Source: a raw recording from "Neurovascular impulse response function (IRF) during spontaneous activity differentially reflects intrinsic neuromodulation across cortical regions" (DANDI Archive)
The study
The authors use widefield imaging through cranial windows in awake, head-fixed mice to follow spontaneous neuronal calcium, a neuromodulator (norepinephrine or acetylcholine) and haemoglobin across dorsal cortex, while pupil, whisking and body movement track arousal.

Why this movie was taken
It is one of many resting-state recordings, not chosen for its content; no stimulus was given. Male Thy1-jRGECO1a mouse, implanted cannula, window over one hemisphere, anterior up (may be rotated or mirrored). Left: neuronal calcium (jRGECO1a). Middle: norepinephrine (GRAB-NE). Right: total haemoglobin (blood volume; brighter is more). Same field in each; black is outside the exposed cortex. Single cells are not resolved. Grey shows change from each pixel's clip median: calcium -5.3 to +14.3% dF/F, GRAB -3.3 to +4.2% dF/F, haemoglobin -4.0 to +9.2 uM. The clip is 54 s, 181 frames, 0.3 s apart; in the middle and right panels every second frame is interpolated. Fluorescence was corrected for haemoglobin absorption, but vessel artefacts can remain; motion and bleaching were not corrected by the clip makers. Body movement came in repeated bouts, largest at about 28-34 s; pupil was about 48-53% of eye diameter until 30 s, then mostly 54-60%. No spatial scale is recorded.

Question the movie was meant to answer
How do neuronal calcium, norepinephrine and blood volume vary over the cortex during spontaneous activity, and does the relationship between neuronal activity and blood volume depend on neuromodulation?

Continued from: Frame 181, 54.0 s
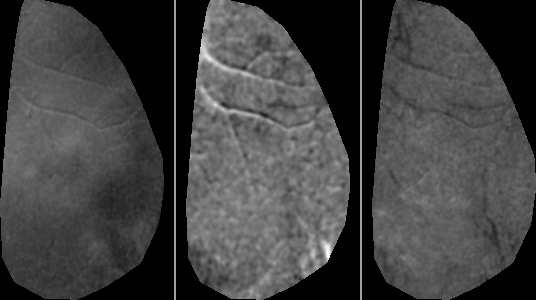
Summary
In this awake cortex, excitatory neurons alternate every few seconds between quiet and regional or broad activity. The recorded body movement swells on a similar rhythm of about 4 s, so movement or the arousal behind it probably supplies much of the shared drive. Pial vessels often follow about 0.6–1.2 s later: winding, branching vessels, probably arterioles, fill first, while straighter trunks, probably veins, stay full longer. After broad calcium activation at 9.0–9.9 s, these branches fill by 10.8 s. From 12 to 28 s both signals cycle, but activations at 21.6 and 26.7 s bring no blood gain.

The largest movement bout brings a sensorimotor surge from 28.8 s, sustained until about 34.8 s. Arterioles dilate by 30.0 s, blood peaks near 31.8 s, is still high at 35.1 s and has mostly returned by 36.6 s as neurons fall silent. Smaller cycles follow, with blood peaking at 40.2, 45.6, 48.6 and 50.4 s. GRAB-NE opposes blood volume anteriorly and posteriorly but rises with it in mid-hemisphere. By 54.0 s mid-hemisphere neurons re-engage and blood is near its median.

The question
This movie answers the first part fairly well and the second only partly. Calcium varies quickly and regionally; blood follows more broadly, and GRAB-NE varies less. Coupling is not constant. The largest bout brings by far the largest blood gain, but across the smaller activations the gain, from none to about 5 uM, does not track the calcium rise. Posterior cortex gains nearly 5 uM after the 39.6 s flare and about 2.6 uM after 49.5 s, but almost nothing after 45.9 s. For the same calcium, sensorimotor blood also sits nearly 2 uM higher after 36 s than before 28 s, when the pupil was smaller, which could be arousal or slow recovery from the bout.

Norepinephrine's part is unproven. GRAB-NE mirrors blood at once, inversely in posterior cortex and directly in mid-hemisphere, and a mutant sensor that cannot bind norepinephrine shows the same centre-versus-margin pattern and brightens by about 2% in a movement bout in another mouse. In other work plain GFP also changes with locomotion by amounts comparable to GRAB sensors (PMC12119086). Brief rises everywhere at 1.2, 28.8 and 39.0 s, as neurons activate, are the best candidates for release, but motion accompanies at least the later two.

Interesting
1. Posterior cortex flares within the same sharp lateral border after or with sensorimotor activity, at 39.6 and 45.9 s. Self-motion signals may reach visual cortex. The repeat is clear; its identity and cause are uncertain. Map visual areas in this mouse, align flares to movement, and silence motor or thalamic input.

2. Anterior GRAB-NE rings reverse, bright at 0.0 s, absent at 21.6 s and dark at 35.1 and 40.5 s. Their contrast follows local blood almost perfectly in reverse throughout, and they recur in the same place in another recording of this mouse. They are probably a fixed pattern of expression or tissue whose signal blood absorption modulates; I am fairly confident that they do not show local release. Compare baseline expression maps and a mutant sensor in the same mouse.

3. Posterolateral vessels stay depleted while mid-hemisphere blood rises (35.1, 40.5 s). They may be veins awaiting inflow, or veins that empty with movement, as large draining veins do early in locomotion (PMC11931294); local constriction is another possibility. The contrast is clear, its cause uncertain. Measure vessel diameter and flow by two-photon imaging, with and without adrenergic blockers.

